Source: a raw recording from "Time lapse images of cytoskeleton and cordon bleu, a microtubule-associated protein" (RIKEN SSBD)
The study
The authors ask how microtubules affect condensate formation and actin assembly by the actin nucleator Cobl (cordon-bleu) at epithelial junctions. They combine recordings of cells with assays on purified proteins.

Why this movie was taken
It is one of several recordings of a cell-free actin polymerization assay comparing actin alone, actin with Cobl, and actin with Cobl plus microtubules. This is the last condition, apparently one of three recordings of it. Actin monomers (1 µM, rabbit skeletal muscle, 20% Alexa Fluor 488-labelled) were mixed into polymerization buffer with 100 nM full-length FLAG-tagged mouse Cobl and 8 µM taxol-stabilized microtubules. Grey is actin only; Cobl and microtubules are present but not imaged. Single-panel TIRF, showing material close to the glass, which is coated with inactivated (NEM) myosin to tether filaments. Room temperature, 0.5% methylcellulose. Field 82 µm wide, 0.16 µm per pixel; 91 frames, 10 s apart, 0 to 15 min from the first frame. The delay after mixing is unknown. Frames are lightly smoothed, with fixed contrast (gamma 0.85) and no bleach or drift correction; brightness cannot be compared between movies.

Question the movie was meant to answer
How does actin assemble over time, in amount and arrangement, when both Cobl and microtubules are present?

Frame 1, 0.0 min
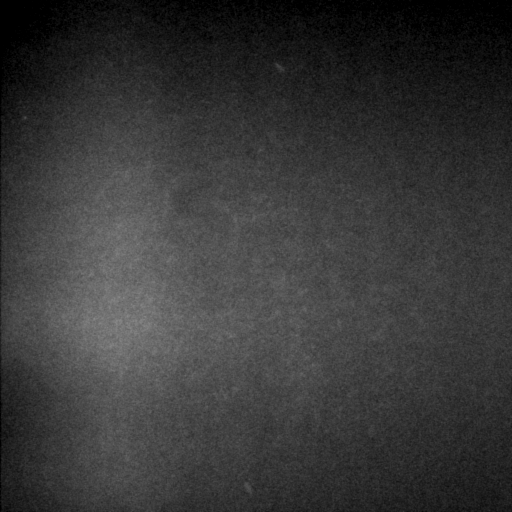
This is a reconstituted system in which purified actin must assemble itself. Actin monomers join a filament readily, mostly at its barbed end, but starting one is slow because dimers and trimers fall apart. Cobl lowers that barrier: in other work its three actin-binding WH2 domains gather monomers into a seed. Here 1 µM actin, well above the roughly 0.1 µM needed for barbed-end growth, meets 100 nM Cobl and 8 µM tubulin polymer as taxol-stabilized microtubules. Cobl is described as microtubule-associated, so the microtubules might concentrate it and focus nucleation along their lattice, or sequester it; the experiment tests how much actin forms and whether it is scattered, aligned or bundled. Inactivated myosin holds filaments near the glass without pulling them.

At this moment most of the actin is probably still monomeric, since the labelled protein gives a diffuse haze with no clear filament network. Two isolated rods, about 2 µm long, may be early filaments or small bundles, and faint mottling near the centre could be the first short polymers, though it barely exceeds the noise. The broad brightness gradient probably reflects uneven illumination, so it should not be read as local actin enrichment. Microtubules and Cobl are unseen, so any association with them can only be inferred.

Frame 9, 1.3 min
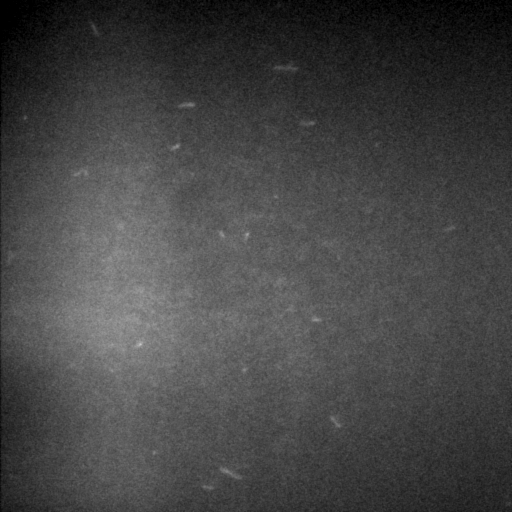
Actin is now polymerizing: the count of distinct filaments rises from two to about fifteen, and those already present lengthen. The two original rods grow from just under 2 µm to about 4 µm in 80 s, roughly 1.7 µm/min or 10 subunits per second. That is about what other work gives for one free barbed end at 1 µM actin, so these look like ordinary elongating filaments, and monomer is probably still plentiful.

The newcomers appear one by one as short specks or rods, and some then lengthen, which fits continuing nucleation, though filaments formed in solution may also be landing on the glass. Both original rods swivel or shift as they grow, so the myosin tethers still hold them loosely.

The filaments remain scattered, without clear bundles or shared tracks, giving no sign yet of templating along microtubules. The central mottling has not resolved into filaments, so it is weak evidence for early polymer.

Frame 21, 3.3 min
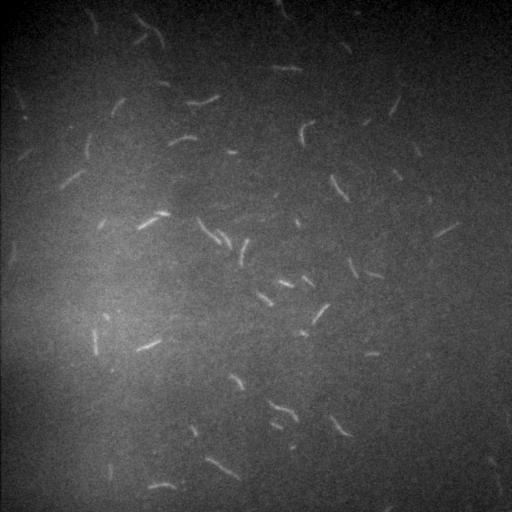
Actin assembly is now gaining both filament number and length: about 15 filaments become roughly 50 in two minutes, with newcomers throughout. Several followed from specks or short rods lengthen by about 1.3 to 1.6 µm/min (8 to 10 subunits per second), close to the earlier rate, so free monomer is probably still far from exhausted. One of the two original rods has slowed to about 0.4 µm/min; its growing end may be blocked or out of view above the glass.

Some newcomers start as specks and lengthen, but others appear within 20 s already 3 to 4 µm long, too long to have grown there in that time. These almost certainly formed in solution and then landed, so the surface count mixes nucleation with capture.

Near the centre, one such arrival lies beside an existing filament, perhaps by chance. Elsewhere, orientations vary and many filaments bend or hook, unlike stiff microtubules, so lengthwise templating is still not evident. Cobl's contribution to nucleation cannot be separated here without the actin-alone control.

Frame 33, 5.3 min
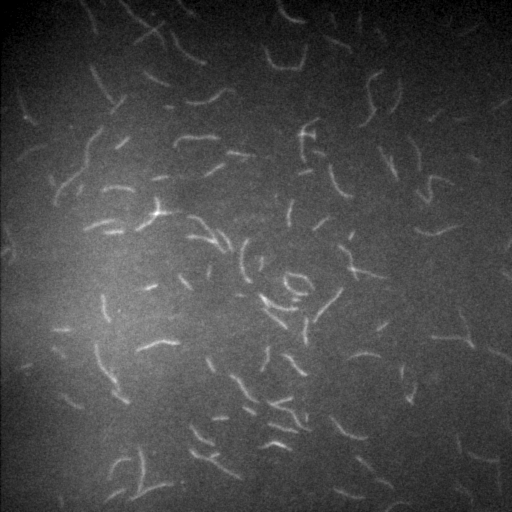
Actin assembly is still in its productive phase: roughly 50 surface filaments become about 100, while measurable ones keep lengthening at 1.2 to 1.5 µm/min (about 7 to 9 subunits per second). Elongation has slowed little, so monomer is probably not yet limiting; total polymer rises because more filaments are growing, not because each grows faster. The original rod that had nearly stalled resumes at about 1.2 µm/min, so its end was only temporarily arrested. Growth pauses are known for filaments tethered by inactivated myosin without any nucleator (PMC4375888).

Filaments now meet as the surface fills. Two join end to end on the left into an apparent 14 µm filament, which growth alone does not explain. Others cross, forming persistent bright junctions, and rods 3 to 4 µm long land against existing filaments within 20 s; one attaches to the far end of the resumed rod and turns it into a U. These Y, U and star shapes probably reflect overlap and joining rather than branching, since no Arp2/3 complex is listed; Cobl or microtubule bridging is possible but untested here.

Orientations remain mixed and many filaments curve, so there is still no long, straight bundling suggesting microtubule templating.

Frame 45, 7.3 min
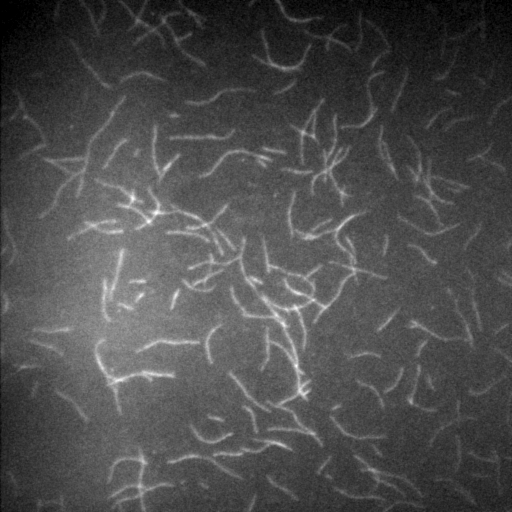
Actin has moved from scattered filaments toward a patchy, partly connected network, because assembly continues and neighbours now meet. Surface filaments rise from about 100 to roughly 150, and isolated ones still lengthen by 1.1 to 1.7 µm/min, so monomer still seems plentiful. A few do not grow: a short arc right of centre stays near 5 µm throughout these two minutes and may have a blocked end. Landing still inflates the count: on the left, a rod about 8 µm long appears within 20 s.

Near the centre, a curved filament grows into an existing bright cluster; a stretch about 6 µm long then lands below it within 10 s and joins a filament further down, completing a composite strand over 20 µm long. Its brighter stretches suggest side-by-side overlap, the first sign of local bundling. Methylcellulose crowding could cause this, as could crosslinking by Cobl or an unseen microtubule.

Above and to the right, a star-shaped cluster is built in steps. A filament about 5 µm long lands on the tip of a curved filament already in place, swings across it, and further arms arrive or grow in over the next minute. The star is therefore a meeting point of separate filaments; why they collect there, whether by chance or on hidden Cobl or a microtubule, is not shown. The central strand bends along its length, so templating along a stiff microtubule remains unproven.

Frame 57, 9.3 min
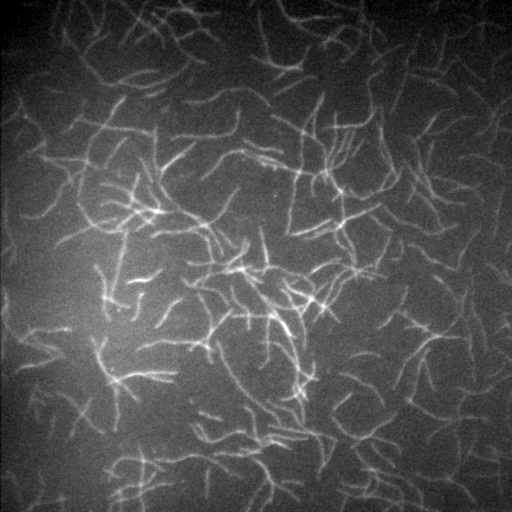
Actin is still elongating, and growing filaments increasingly link separate clusters into a network with dense patches and open gaps. A rod left of centre lengthens from about 3.3 to 6 µm, or 1.4 µm/min (8 to 9 subunits per second), so monomer still appears plentiful. Surface filaments probably approach 200, but overlaps now make counting unreliable.

Contact does not mean fixed attachment. Right of centre, the long arm of a hook separates from two neighbouring rods, swings back, separates again and extends upward to meet another filament. This supports overlap or weak contact over branching. In contrast, about 4 µm of the central strand brightens and stays bright, so local bundling is more convincing; methylcellulose crowding, Cobl or microtubules could cause it.

Nearby, the paired rods become part of a fairly straight composite about 15 µm long. An unseen microtubule could guide it, but most other filaments remain curved and variously oriented, so widespread templating is still unsupported.

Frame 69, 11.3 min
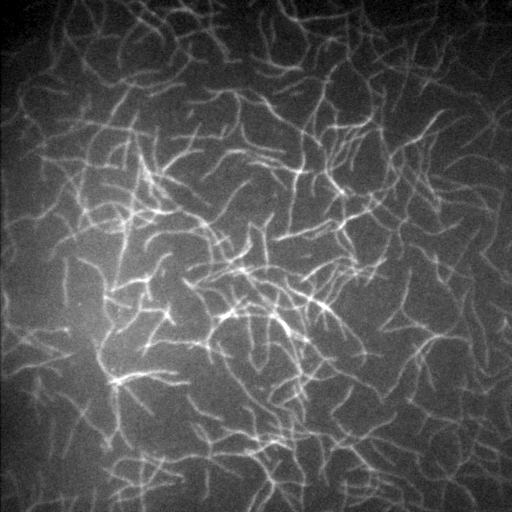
Actin assembly now mainly thickens and connects the network, with new filaments filling gaps and overlaying occupied paths. Traceable tips still advance about 1 to 1.5 µm/min (6 to 9 subunits per second), so there is at most modest slowing and monomer is probably not yet scarce.

The central bright bundle persists, and beside it a second stretch along an arching strand brightens over about 90 s and stays bright. Local bundling is therefore spreading. Another dense patch builds at upper left, probably by both growth and capture. Just below the arch, a short rod appears ahead of a descending filament and the gap then closes, making part of a V; joining explains this lengthening better than fast elongation.

Right of centre, the composite that might follow a microtubule gains a bent continuation. A stiff microtubule could not underlie that whole path, but other filaments simply meeting the end of the straight part would give the same bend, so guidance of the straight stretch is neither supported nor excluded. Crowding, Cobl or short microtubule bridges all remain possible causes of bundling.

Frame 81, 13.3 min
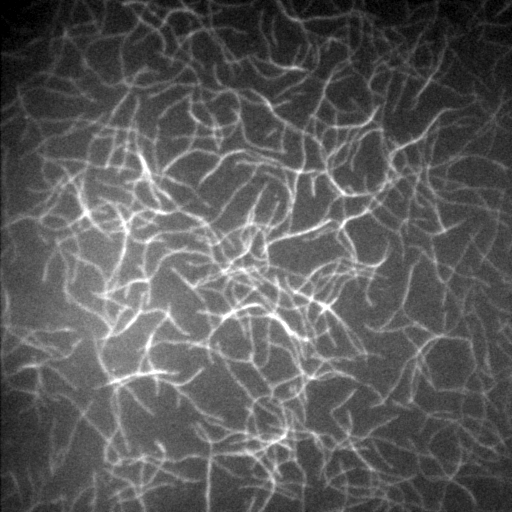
Actin is still polymerizing, but the main change is now coarsening: filaments that meet increasingly lie along one another and stay together. The two bright central stretches are joined into a nearly continuous arched bundle about 16 µm long; the crown between them brightens in a single 10 s step near 12.3 min and stays bright, which suggests that another filament was caught alongside rather than grown there. The upper-left patch tightens into a bright strand. The paired rods right of centre also brighten along a common path, although a dimmer companion still lies beside it. Crowding by methylcellulose would favour such side-by-side contact; Cobl or short microtubule bridges could add to it.

Elongation has not stopped. Free arms of a Y-shaped figure on the right lengthen by roughly 1.1 to 1.5 µm/min, so monomer is probably still well above the critical concentration. Left of centre, a filament barely lengthens, then continues several micrometres further within 20 s, which implies joining or capture rather than growth.

The strongest bundle is curved, and other filaments outline rounded gaps. Long, stiff microtubules are therefore unlikely to be setting the overall layout, although local attachment remains possible.

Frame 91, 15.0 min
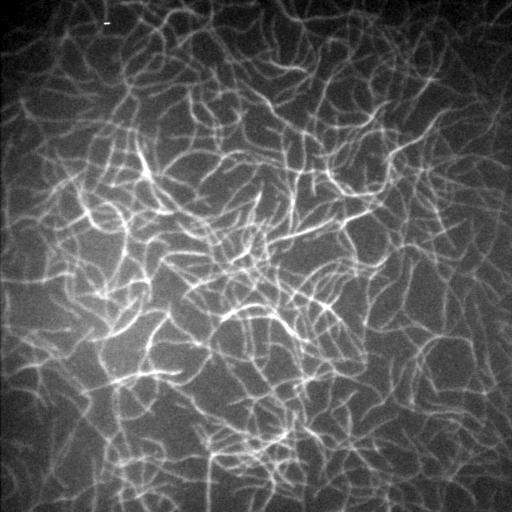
Actin ends the recording still assembling, with no clear plateau, as its filaments link and rearrange into a denser network. A free filament left of the arched bundle advances about 2 µm and meets the neighbouring node, broadly matching earlier growth rates, so monomer is probably still available. Capture also continues: beneath the lower-left bundle a short stretch of filament shows first, and 10 s later about 7 µm of it lies on the glass and meets a short branch already hanging from the bundle, closing an arc too quickly to have grown.

The bright stretches of the arched bundle hold together without splitting. Only the loose end of the upper strand, where the two halves meet, swings away for roughly 40 s and then settles back. That contact is evidently weak, which fits methylcellulose crowding: in other work methylcellulose above about 0.2% bundles actin without any bundling protein (PMC2443286). Flexible Cobl or microtubule bridges remain possible.

The paired rods now belong to a nearly straight strand about 18 µm long, the best candidate for microtubule guidance here, though nothing in the movie shows a microtubule there. Overall, curved paths still dominate: local bundling is clear, widespread templating is not. This recording alone cannot tell whether Cobl or microtubules changed actin's amount.

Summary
Purified actin turns from mostly monomer into a surface network. Starting filaments is the slow step, which Cobl is known from other work to ease; once started, filaments elongate readily, mainly at their barbed ends. At 0 min only two rods stand out. About 15 filaments are present at 1.3 min, 50 at 3.3, 100 at 5.3 and 150 at 7.3 min, partly because filaments formed in solution land on the glass. Most measurable tips advance about 1.1 to 1.7 µm/min (roughly 7 to 10 subunits per second) until at least 13.3 min, close to the 9 per second expected at 1 µM actin on inactivated myosin (PMC4375888). Monomer is therefore probably not scarce, and polymer grows chiefly through more growing filaments.

From about 4 min filaments meet, cross and join. After 7.3 min they link into a patchy network, and local bundles appear: the arched central bundle starts at about 8 min, gains a second stretch by 10.8 min and a crown joining the two at about 12.3 min. At 15 min a denser network of curved filaments, bundles and open gaps is still assembling, with no clear plateau.

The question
With Cobl and microtubules present, surface actin rises from almost no filaments to a dense network, and the increase is clear at 3.3, 7.3, 11.3 and 15.0 min. The arrangement goes from scattered single filaments (3.3 min) to connected clusters (7.3 min) to a network with local bundles (11.3 and 15.0 min). Most paths are curved and variously oriented, so long, stiff microtubules do not visibly template the overall layout; local association remains possible because microtubules and Cobl are unseen.

The matched recordings suggest that this mixture assembles the most surface actin. Traced filament length at 15 min is roughly 3.1 to 3.3 mm in two recordings with Cobl and microtubules, 1.3 and 2.0 mm in two with Cobl alone, and 1.1 and 1.5 mm in two with actin alone. Going from 0.15 to 1 mm, a measure less sensitive to the unknown mixing delay, takes about 4 to 5 min with microtubules and 7 to 10 min in the other four. Contrast differs between recordings and each group here is only two, so the ranking is firmer than the numbers, and the difference between Cobl alone and actin alone is not secure. More nucleation and more capture at the glass are not separated, and no microtubules-without-Cobl recording is available.

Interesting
1. Adding microtubules to Cobl goes with faster accumulation of surface actin, while tips grow at ordinary rates; two filaments followed in actin alone also lengthen at about 1.2 µm/min. This points to more filaments rather than faster ones, perhaps because microtubules gather Cobl into nucleating sites, but microtubules might also help filaments reach or stay on the glass. Confidence is moderate for the difference, low for the cause. Labelled Cobl and microtubules, a microtubules-only control and a bulk pyrene-actin assay would test it.

2. Bundles form without visible microtubule tracks, and bright, thickened strands also appear in both actin-alone recordings. Cobl and microtubules are therefore not required for bundling; methylcellulose at this concentration range bundles actin by itself (PMC2443286). Confidence is high that they are not required, low on whether they add to it in this mixture. Varying methylcellulose at matched filament density would discriminate.

3. Some filaments stop while neighbours grow. One original rod nearly stalls between 1.3 and 3.3 min and then resumes at about 1.2 µm/min; a short arc right of centre gains no visible length of its own from 5.3 min onward, although later filaments overlap it. Pauses occur on inactivated myosin without Cobl (PMC4375888), so tethering is a sufficient explanation for the first; a blocked end, by Cobl or a contaminant, could explain the second. Confidence is moderate for the behaviour, low for the cause. Imaging labelled Cobl at tips, and comparing stall frequency without Cobl, would test it.

